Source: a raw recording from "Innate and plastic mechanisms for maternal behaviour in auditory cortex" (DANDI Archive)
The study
The authors image calcium in excitatory or inhibitory neurons of the auditory cortex of female mice while playing pure tones, recorded pup distress calls, and calls morphed to be faster or slower. They ask how much of the cortex's sensitivity to pup calls is innate, and how experience with pups and oxytocin shape it.

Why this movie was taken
It is one of many recordings made to compare cell types, animals and sound sets; it was not chosen for what it shows and may be uneventful. It shows left auditory cortex in vivo in a pup-experienced virgin female (C57BL/6) co-housed with a mother and litter. Two-photon imaging of a calcium indicator (type not recorded) in inhibitory neurons; a cell brightens as calcium rises with firing. Pup calls with changed inter-syllable interval were played, apparently from call 71b, listed as a prototype; sound times are not stored. One grey panel, 230 frames about 0.26 s apart, 0 to 58.62 s, from raw frames 1569-1802 of 2020. Running mean of 5 frames (1.3 s), so fast changes are blurred; light smoothing, fixed contrast. Not corrected for motion or bleaching. Flickering grain is photon noise. Scale not recorded; the picture may be rotated or mirrored.

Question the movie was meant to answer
Do inhibitory neurons in an experienced female's auditory cortex respond to pup calls of different tempo, and if so, to which?

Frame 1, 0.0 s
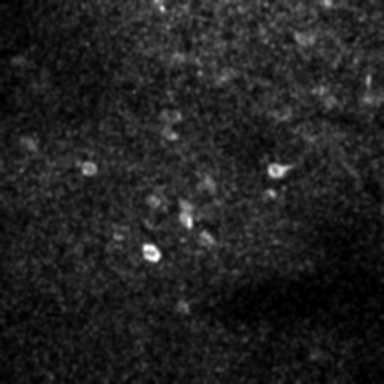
Inhibitory neurons are scattered sparsely through this patch of auditory cortex, as expected for GABA-releasing cells that make up roughly a fifth of cortical neurons. The unlabelled excitatory cells they control occupy the dark tissue between them. Sound reaches these interneurons through thalamic and local excitatory synapses. When they fire, voltage-gated channels admit calcium and the indicator brightens, while their GABA limits how strongly and how long neighbouring neurons respond. Distress calls are trains of syllables, and changing the interval between them tests whether inhibition follows a preferred tempo. In work on other females, pup experience and oxytocin have reshaped cortical responses to calls; this co-housed virgin should already have had that experience.

At this moment a few somata stand out. Three are rings with dimmer centres, because the indicator fills the cytoplasm and is largely kept out of the nucleus, which usually marks a healthy cell. One of them tapers into a process, probably a proximal dendrite. About a dozen others are faint, either quiet, weakly expressing or partly out of focus, and the diffuse haze is probably neuropil. One frame cannot separate high resting calcium or heavy expression from firing, so this is the baseline, not evidence of a call response.

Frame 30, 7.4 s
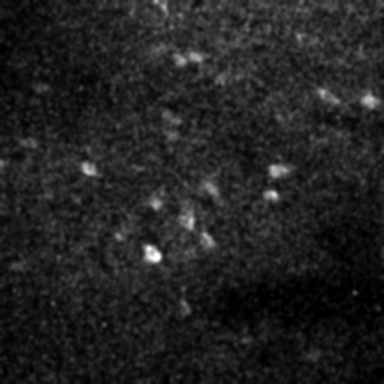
Several inhibitory neurons brighten together between about 6 and 7 s, which suggests shared synaptic drive rather than one cell acting alone. Two closely apposed neurons, barely visible at first, lead and join this: one rises from about 3.5 s, its partner only from about 5.6 s, and both remain above baseline at 7.4 s. Over the same second the small cell beside the tapered neuron more than doubles its signal, the cell with an upward process and its neighbour brighten, and the neuropil between somata gains nearly a fifth. Calcium entering fine dendrites and axons during collective firing would brighten neuropil this way. The tissue hardly moves sideways at that moment, so movement explains the shared gain less well.

Changes in depth probably still contribute, because the tapered neuron's process shortens and the ring-shaped cells lose their dark nuclear centres. The brightest neuron only fluctuates, so its brightness probably reflects strong expression or high resting calcium. Without sound times, the shared rise could be a response or spontaneous.

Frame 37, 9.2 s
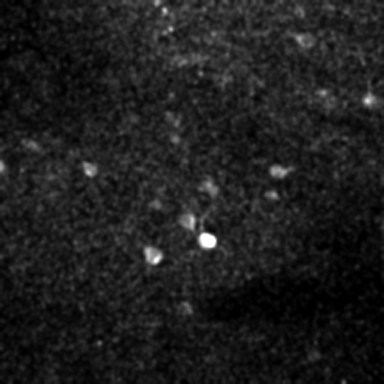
One inhibitory neuron fires strongly here, the clearest single-cell activity so far. This cell, just beside a moderately bright neighbour, begins to climb at about 7.7 s, reaches the top of the display range by 8.7 s and stays there at 9.2 s. Its spikes probably came as a burst or sustained train, opening voltage-gated channels faster than pumps and buffers could clear the calcium. Thin processes also appear above its soma, consistent with calcium in its proximal dendrites, although focus may help. Averaging blurs the onset, so the true rise may be much faster.

The neuropil across the field also gains about a quarter near 8.2 s and is back to baseline by 9.2 s, so many fine processes may have been active briefly. The brain shifts sideways at the same time, though, and probably in depth: the formerly brightest neuron dims, a new ring-shaped cell appears toward the far edge, and most other somata, including the closely apposed pair, fade. That cannot easily explain so large a gain in one cell. Its neighbour does not follow, so the strong drive was selective; a call response remains unproven without sound times.

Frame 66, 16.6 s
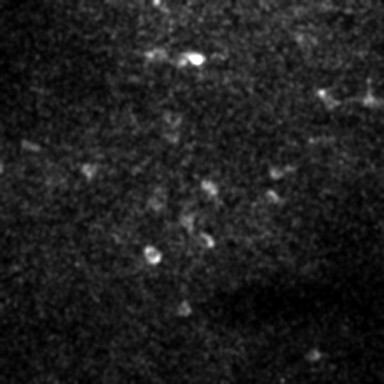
The inhibitory neuron that fired near 9.2 s has fallen quiet. Its calcium signal drops sharply by 10.5 s, uncovering the darker nucleus, and is low by 11.8 s. That fits a short burst whose calcium was pumped out and buffered, rather than a sustained train, although the soma later narrows to a crescent, so a changed optical section may exaggerate the loss.

One of the closely apposed pair, the cell that brightened first near 4 s, then probably fires much more strongly. Only faint signal lies there at 10 s, yet the cell is near the display ceiling by 11.8 s and still there at 16.6 s. Repeated spiking could hold its calcium up that long, but so could the cell settling into focus. Its partner rises only a little, and nearby cells change little at the onset, which favours firing. Some depth change is likely, though: by 16.6 s multipolar dendrites are clearer on one cell and the tapered neuron has dimmed steadily.

The two cells are active in sequence, not together, so this shows no shared call response.

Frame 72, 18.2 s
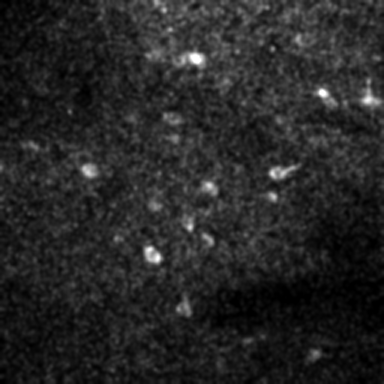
Many inhibitory neurons and the neuropil around them begin to brighten together, the start of a shared activation of this network. From about 17.2 s the tapered neuron roughly doubles its signal along with its proximal dendrite, the multipolar cell and its neighbour brighten while keeping their shapes, and one interneuron far from the tapered cell turns from a dim, ragged soma into a bright disc by 17.7 s. The neuropil across the whole field has gained about a third by 18.2 s. Calcium entering dendrites and axons during collective firing would raise somata and neuropil at once; in other interneurons, neuropil signal has been shown to follow the population's collective spiking (PMC6338468).

The tissue hardly moves sideways here, so movement is a weaker explanation, although some depth change is possible because a thin process near the multipolar cell fades.

The recruitment is incomplete: the central neurons scarcely change, and the neuron that lit up by 11.8 s stays near the display ceiling, falling slightly. Sound could have driven this, as could arousal or movement of the animal, and no tempo can be read from it.

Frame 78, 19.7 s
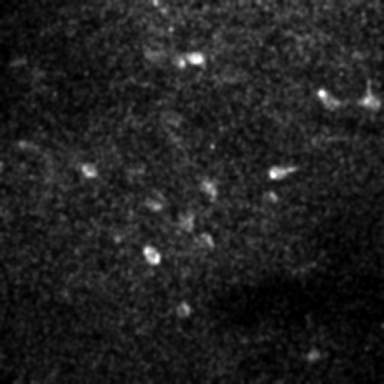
The shared activation of the inhibitory network peaks and then subsides. Neuropil over the whole field is almost half brighter than baseline at 18.4 to 18.7 s and nearly back by 19.7 s, about as long as a brief burst of collective firing followed by calcium clearance would last. This peak comes about 10 s after the smaller neuropil rise near 8.2 s.

The tapered neuron joins it most clearly: its soma fills and reaches its brightest at 18.7 s with the dendrite bright as well, then dims. The multipolar cell, its neighbour, the ring-shaped interneuron far from the tapered cell and the triangular soma beside the vessel-shadowed region peak within the same second, and the small cell pressed against the near-ceiling neuron peaks by about 19.4 s. The two central neurons do not rise, which rules out a simple change in illumination or gain.

Depth may shift slightly too, because the triangular soma loses its upward process and becomes round, but the tissue hardly moves sideways. Sound, or movement and arousal it provokes, could cause this, and sound times are not stored.

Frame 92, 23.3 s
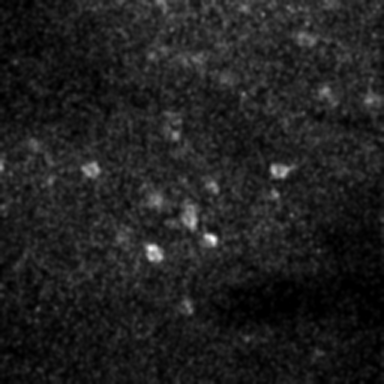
Most of the recently active inhibitory neurons dim, partly as calcium clears and later as the brain moves. The neuropil is at baseline throughout most of this interval, so the shared activation is over. The near-ceiling neuron and the small cell pressed against it are bright until 20.2 s, shrink by 21.0 s and are nearly lost by 23.3 s. The neuron with the upward process fades mainly between 20.5 and 21.5 s, its neighbour mostly after 22.0 s, while a far-edge soma emerges from about 21.0 s. Calcium clearance after firing could produce the earlier losses; from about 23.0 s the tissue slips sideways quickly, so a changed optical section probably adds to the later ones.

The tapered neuron now shows a ring around a dark nucleus at moderate brightness, as expected once its firing had stopped, though depth could contribute.

One central interneuron is the best candidate for added activity: it grows from a dim crescent to a bright, filled soma over about three seconds. Repeated spikes could build calcium this way, but so slow a rise with a changing outline fits movement equally well. No tempo preference emerges.

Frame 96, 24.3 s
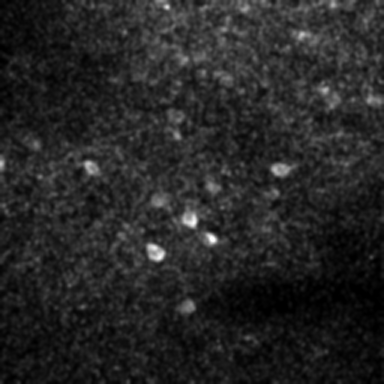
A second shared activation of the inhibitory network is probably beginning while the brain is moving. The neuropil becomes steadily brighter and more textured, about a third above baseline by 24.3 s. Many fine dendrites and axons carrying calcium together would produce this, and sound-driven input is one possible cause. The mean signal itself rises, so averaging over noisier frames cannot explain it. The brain slips sideways over the same second, though, and a section richer in processes could contribute.

The elongated central soma brightens with the neuropil, losing its upper part as its lower part becomes a compact cell, mostly between 23.8 and 24.3 s. Spiking could add calcium to that cytoplasm, but would not by itself reshape the outline. The tapered neuron's dark nucleus becomes less distinct without brightening, and the isolated interneuron beside the dark, probably vessel-shadowed region turns from a ragged patch into a smooth disc and brightens. These mixed outlines fit different levels of each cell coming into view.

The tapered neuron and the near-ceiling cell of 18 s do not rise, so any recruitment differs from the one near 18.7 s.

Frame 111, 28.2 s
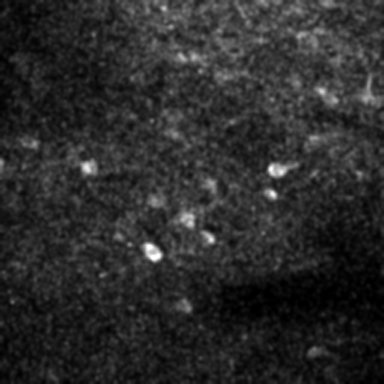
Two shared activations pass through the inhibitory network here. Neuropil is brightest at 25.1 s, over 40% above baseline, settles by about 27.4 s, and then climbs steeply again to more than half above baseline by 28.2 s. The first coincides with a sideways slip of the brain, so part of it may be a changed section. The second comes about 10 s after the peak near 18.7 s.

The tapered neuron and the small cell beside it join the second rise: both are dim at 25.6 to 26.1 s, then brighten together, mostly between 27.6 and 28.2 s. The tapered cell's dendrite brightens too, as calcium entry would cause, and shared synaptic drive could recruit soma, neighbour and neuropil at once.

Other cells change separately. A long, straight process, probably a dendrite, is visible at the first neuropil peak, fragments by 25.6 s and is gone by 26.1 s, far too quickly for growth or retraction; falling calcium or movement could hide it. The central somata dim before 28.2 s. The brightest ring-shaped neuron gains by 26.1 s and largely keeps it. No tempo preference can be read.

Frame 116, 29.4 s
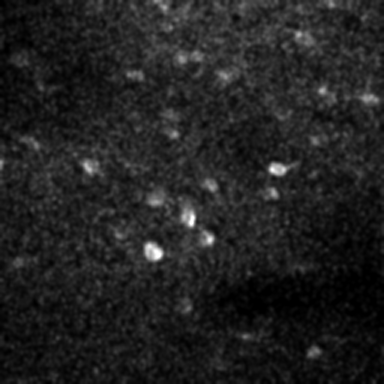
The shared activation of the inhibitory network peaks and decays within about a second. Neuropil across the whole field is about two thirds above baseline at 28.4 s, the strongest so far, and only slightly raised by 29.4 s. The far-edge haze dims as part of this decay, so calcium clearing from many fine processes explains it better than a shifted section. The tapered neuron reaches its brightest at about 28.7 s and then eases, as it did near 18.7 s; the small cell beside it has already begun to fall. That repeat makes the tapered cell a candidate for whatever drives these shared events.

The two central neurons are offset. The larger gains a bright side from 28.4 s and becomes a strong, elongated streak by 28.9 to 29.4 s, and its smaller neighbour brightens mainly after 28.9 s, when neuropil is falling. Local excitation could recruit them late, yet the larger has taken this outline before and the brain moves a little, so cytoplasm may simply be returning to the section.

Sound or movement of the animal could trigger the shared rise; no tempo preference can be assigned.

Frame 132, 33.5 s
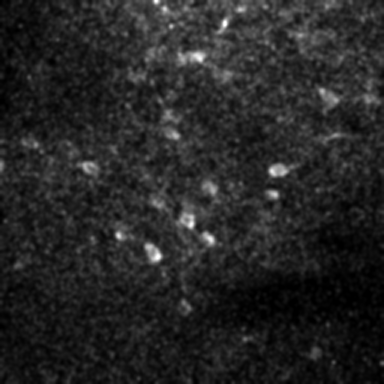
One inhibitory neuron, next to the cell with the upward process, is the best candidate for a brief burst of firing. Its outline is already elongated at 30.2 s, but its signal nearly doubles to a peak between 32.3 and 32.8 s and falls by 33.5 s. Calcium entry followed by clearance would give that sequence, although the soma becomes triangular as it dims, so a changed section probably contributes to the fall.

A smaller shared activation comes first: the neuropil rises more than a quarter above baseline at about 31.2 s and the tapered neuron brightens with it, then both fall by 32.3 s. The small cell beside the tapered neuron, another beside the brightest ring-shaped neuron and the closely apposed pair brighten from about then, reaching their highest at 31.7 to 32.8 s or later. Shared input could recruit this group. Neuropil climbs again by 33.5 s. These rises come within a few seconds of each other, so not every shared event keeps the roughly 10 s spacing.

The larger central neuron fades from its bright streak, then shows a ring around a dark nucleus at 33.5 s, which weakens my case for its firing at 29.4 s. No tempo preference can be assigned.

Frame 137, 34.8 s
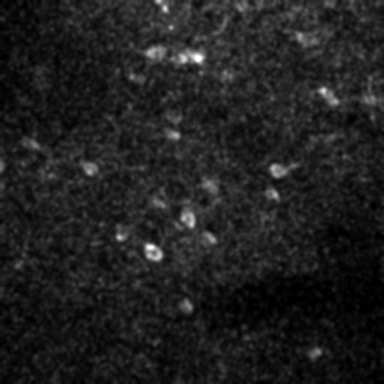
The inhibitory network settles after another modest shared rise. Neuropil is nearly a third above baseline at 33.8 s and close to baseline by 34.8 s, as calcium clearing from many fine processes would show. Two thin processes that stood out almost vanish over the same second, far too fast for retraction; lost calcium can explain that as well as a shifted section.

Some depth change is still likely, because the brightest ring-shaped neuron regains its dark nucleus and the tapered neuron becomes a ring with a thicker dendrite, while the smaller central neuron fades.

One interneuron, beside the closely apposed bright pair, is the best candidate for added activity: its faint soma brightens steadily and is distinct by 34.3 to 34.8 s, while the neuropil falls. Spiking could raise its calcium, but its outline sharpens as it brightens, so it may simply have entered the section. The pair beside it shows no comparable rise.

The cell I credited with a burst near 32.3 s narrows again without recovering its peak, so part of that apparent burst may have been movement. No tempo preference appears.

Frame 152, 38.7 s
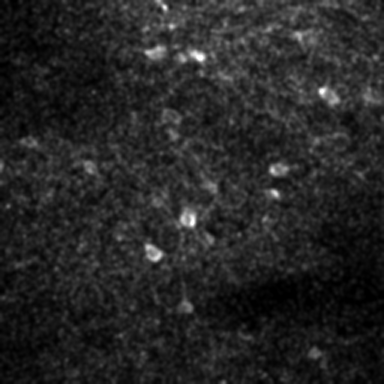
Another shared activation of the inhibitory network begins late in this interval. From about 37.6 s fine dendrites and axons become visible across much of the field, densest toward the far edge, and neuropil is about a third above baseline by 38.7 s. The mean signal itself rises, so averaging cannot explain it, and the brain moves little; calcium entering many fine processes together is the likelier cause. This rise comes about 10 s after the strong one near 28.4 s, as that did after the one near 18.7 s, so a regular trigger such as sound presentation is plausible.

The larger central neuron joins it: its soma brightens strongly by 38.7 s and thin dendrites appear around it, as spikes invading dendrites could cause. A process seems to run toward a distant soma that does not brighten. Several other somata dim or hold steady, so recruitment among visible cells is patchy.

Earlier, the tapered neuron's dendrite shortens by 36.9 s as the small cell beside it brightens, and the small cell near the brightest ring-shaped neuron fades. These opposed changes fit independent firing or depth movement. No tempo preference appears.

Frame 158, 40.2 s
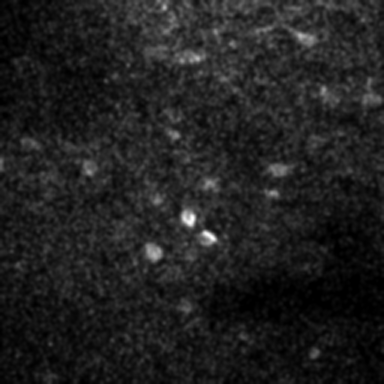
The shared activation of the inhibitory network peaks and fades, and one central neuron brightens as it ends. Neuropil is about a third above baseline at 39.2 s and nearly at baseline by 40.2 s, so the fine dendrites vanish mainly because their calcium clears, although a shifted section may help. The tapered neuron does not brighten this time, unlike near 18.7 and 28.7 s, so its participation varies from one shared event to the next. Different sounds, different states of the animal or a changed depth could explain that.

The smaller of the two central neurons, the same cell that fired near 9.2 s, is faint until 39.4 s, then climbs steeply by 40.2 s while most other somata dim, so a general gain in focus cannot explain it. Spike-driven calcium entry could, but its outline also widens, so more of its cytoplasm may be entering the section. The larger neighbour was already bright and stays so; they also brightened in this order around 29 s.

The tapered and brightest ring-shaped neurons lose their dark nuclei and a far-edge soma emerges with a long process, so some depth change continues. No tempo preference appears.

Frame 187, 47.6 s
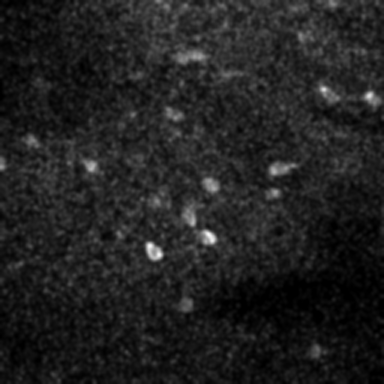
The smaller central inhibitory neuron, which began brightening at 40.2 s, probably fires in repeated bouts. Its signal peaks near 41.0 s, again near 43.8 s, drops by about 44.7 s, then jumps to a nearly filled soma at the display ceiling by 46.3 s and falls back by 47.6 s, as calcium entry followed by clearance would do. It is the same cell that reached the ceiling near 9.2 s, so one interneuron has now shown this large, fast gain twice. Its outline alternates between ring, wedge and disc, so the section shifts as well, but the brightest ring-shaped neuron dims at 46.3 s, which a general gain in focus would not produce.

Its larger partner brightens further at 42.3 s, when neuropil rises briefly by about a sixth, and fades progressively afterwards. A process between them appears at 42.3 s and thins. Calcium clearance fits, and movement probably contributes. The two now diverge, which weakens the idea of shared excitation.

One cell of the closely apposed pair also brightens briefly near 45.1 s, and a ragged soma beside the central cells becomes a filled disc, consistent with refocusing or slow calcium gain. No tempo preference appears.

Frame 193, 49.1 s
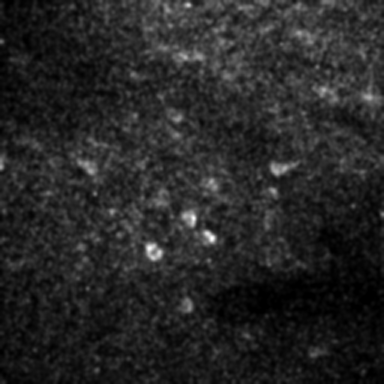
A further shared activation of the inhibitory network is beginning. Neuropil is already slightly raised and climbs from about 48.6 s to a third above baseline by 49.1 s, strongest toward the far edge. The mean signal itself rises, so grain alone cannot explain it, and calcium entering many fine processes together is the likelier cause. It starts about 10 s after the previous strong rise, which peaked near 39.2 s, so it keeps the rhythm of the larger shared events.

The larger central neuron brightens with it: its soma is dim and elongated at 47.6 s, and becomes a bright ring around a dark nucleus by 48.6 to 49.1 s, while its bright neighbour fades slightly. Spike-driven calcium could raise its signal, but the newly exposed nucleus means that the section has also moved through the cell.

That movement shows elsewhere. The outermost of two neurons beyond the tapered cell dims to a star-shaped soma as a long, thin process, probably a dendrite, appears from 48.4 s, far too fast for growth. The disc-shaped soma dims and breaks up. Visible somata are therefore mixed, and no tempo preference appears.

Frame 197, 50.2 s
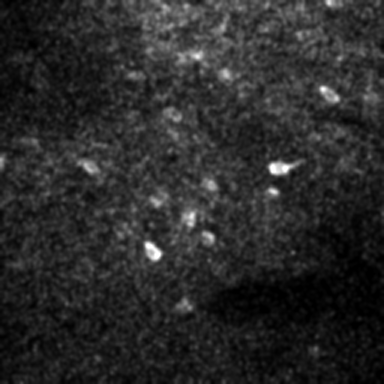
The inhibitory network is at the height of another shared activation, and the tapered neuron takes part strongly. Neuropil across the field is more than half above baseline at 49.9 s and starts to fall by 50.2 s. The tapered soma brightens steadily from 49.4 s to the display ceiling by 50.2 s with its dendrite bright at full length, and the small cell beside it rises more modestly. Calcium entering during repeated spikes would do this, and shared input could recruit somata and neuropil together. The tapered cell also peaked with the strong shared events near 18.7 and 28.7 s, but not with the one near 39.2 s, so it may respond to only some of the events that drive the network.

Depth movement still contributes. Beyond the tapered cell, the inner of the two neurons turns from a ragged patch into a crisp ring by 49.9 s, as the outermost cell and its long process fade. The smaller central neuron dims while the larger holds steady.

The recurrence roughly every 10 s suggests a timed trigger, probably sound or movement provoked by sound. Which tempo came with which event is unknown.

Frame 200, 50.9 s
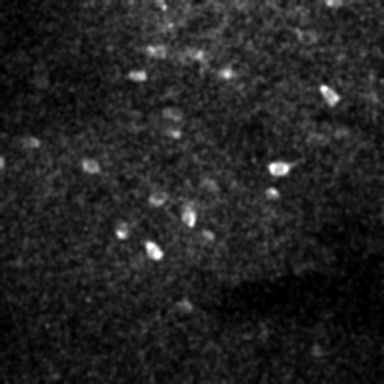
The shared activation of the inhibitory network subsides in the neuropil while several scattered somata are still rising. Neuropil falls from about half above baseline at 50.2 s to about a sixth by 50.9 s, so the fading far-edge haze probably reflects calcium clearing from many fine processes. Slower or later somatic calcium could make cell bodies outlast it. A small cell beside the elongated, near-ceiling soma goes from barely visible to a compact bright cap, and two neurons toward the far edge gain steadily, one becoming a filled, flattened soma and the other emerging from the neuropil. Late shared input could recruit them, but each may also be entering the section as the depth changes.

The small cell is the best candidate for firing, although its signal is strongest on one side, as a section grazing its cytoplasm would also show. The smaller central neuron fades meanwhile.

The tapered neuron passes its peak near 50.5 s and stays near the display ceiling, as its dendrite thins and a dimmer nucleus re-emerges. Its calcium is probably beginning to clear, with a small shift in section. No tempo preference can be read.

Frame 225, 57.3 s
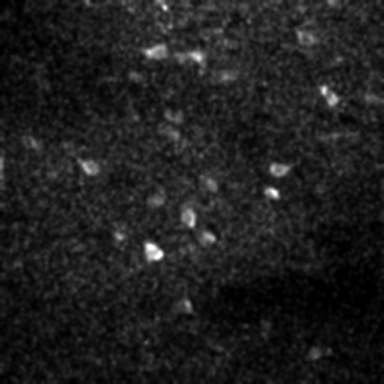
The tapered inhibitory neuron is probably clearing calcium after firing. Its soma falls from the display ceiling to a moderate ring by 52.0 s while its dendrite is still visible, and only by 53.0 s does the dendrite drop out of the section. That order fits calcium loss first and movement second. The small bright cap beside the brightest neuron and two far-edge somata fade by 53.0 s too.

A smaller shared rise then follows. The small cell beside the tapered neuron climbs from about 53.3 s, reaches the ceiling by 56.3 s and eases by 57.3 s. The tapered neuron rises more weakly over the same seconds, as do the brightest ring-shaped neuron, the elongated cell beyond the tapered one and the bright cell beside the closely apposed pair, while neuropil gains about a fifth near 55.3 s. Shared input could recruit this group. It comes only about 5 s after the strong event at 49.9 s, so it falls outside the 10 s rhythm.

The small cell's soma also widens and the brightest neuron's nucleus vanishes, so depth may add to these gains. No tempo preference appears.

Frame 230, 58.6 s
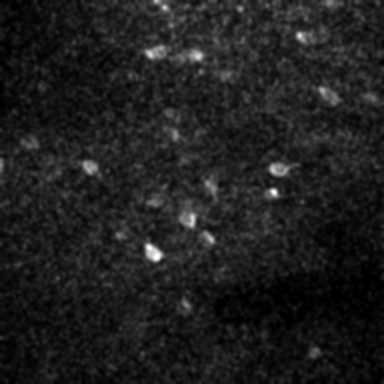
The inhibitory neurons are quiet as a group at the end, with neuropil back at baseline. The small cell beside the tapered neuron is probably clearing calcium after its activity near 56.3 s: its signal falls and shrinks to a bright core by 58.6 s, though a changing optical section could produce the same decline. The small cell near the brightest neuron fades after 57.9 s, and the brightest neuron itself eases while staying bright.

Depth movement is still likely, because the tapered neuron regains its dendrite and a clear ring around its nucleus without brightening much, and the inner neuron beyond it changes from two bright lobes to an oval ring by 58.1 s. A far-edge soma brightens slightly on one side, which refocusing explains at least as well as spiking.

The recording ends about 9 s after the last strong shared event, before another at the same spacing would be complete. Five such neuropil rises, near 8.2, 18.7, 28.4, 39.2 and 49.9 s, suggest that the network was driven on a regular schedule, probably by the sounds. Without sound times, nothing shows which tempo accompanied each rise.

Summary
Inhibitory neurons turn excitatory input into GABA release that restrains neighbouring cells; their spikes admit calcium, which the indicator reports. In this patch they were active both together and singly. The strongest shared signal was in the neuropil, their fine dendrites and axons: it rose across the whole field near 8.2, 18.7, 28.4, 39.2 and 49.9 s, by about 25 to 65%, and each rise faded within a second or two. Smaller or less regular rises came near 6, 25, 31, 34, 42 and 55 s. In other interneurons such neuropil signal reflects collective spiking (PMC6338468). Somata joined patchily: about half of the visible cells rose at 18.7 s, and the tapered neuron joined at 18.7, 28.7 and 50.5 s but not at 8.2 or 39.2 s. One central interneuron also fired strongly by itself, near 9.2 s and again in bouts from 40 to 47 s. The tissue moved too, mostly near 7 to 9 and 23 to 26 s, and nuclei and dendrites came and went, so single-cell gains need care. But the brain hardly shifted sideways at 18.7 s, and some cells stayed flat, so neither sideways movement nor a gain change explains that rise; a depth change cannot be excluded.

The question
The movie answers the first half tentatively and the second half not at all. The inhibitory network probably does respond to the sounds: its five larger neuropil rises recur every 9.7 to 10.8 s. Two other recordings from this mouse and one from another experienced female show a cycle of 10.2 s at nearly the same place in the frame count, as a fixed sound schedule would give; two further animals do not show it clearly. Sound times are not stored, so this remains an inference, and sounds can also evoke small body movements that drive cortical activity, as shown in visual cortex (PMC9905016). One of the matching recordings used pitch-shifted calls, so the response is not special to altered tempo. The rises differ in size, from about 25% at 8.2 s to 65% at 28.4 s, but the order of tempos is unknown, so no preference can be read. Nor can one animal show what experience changed.

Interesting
The shared neuropil rises are the clearest network signal. I am fairly confident that they are real and timed, less so that sound drives them directly. Sound times, with video of the face and body, would separate hearing from movement; sorting rises by call would test tempo tuning.

The tapered neuron joined three of five rises, which could mean that it prefers some calls. Confidence is low: depth varied, and in another recording of the same field it did not follow the schedule consistently. Repeated presentations with depth correction would test it.

The central interneuron active near 9.2 s reached the display ceiling again at 46.3 s, both times without its immediate neighbour and at different points of the 10 s cycle. Selective input, spontaneous bursting or different interneuron subtypes could explain this. I am moderately confident that it was activity; a calcium-insensitive structural marker and subtype labelling would test it.

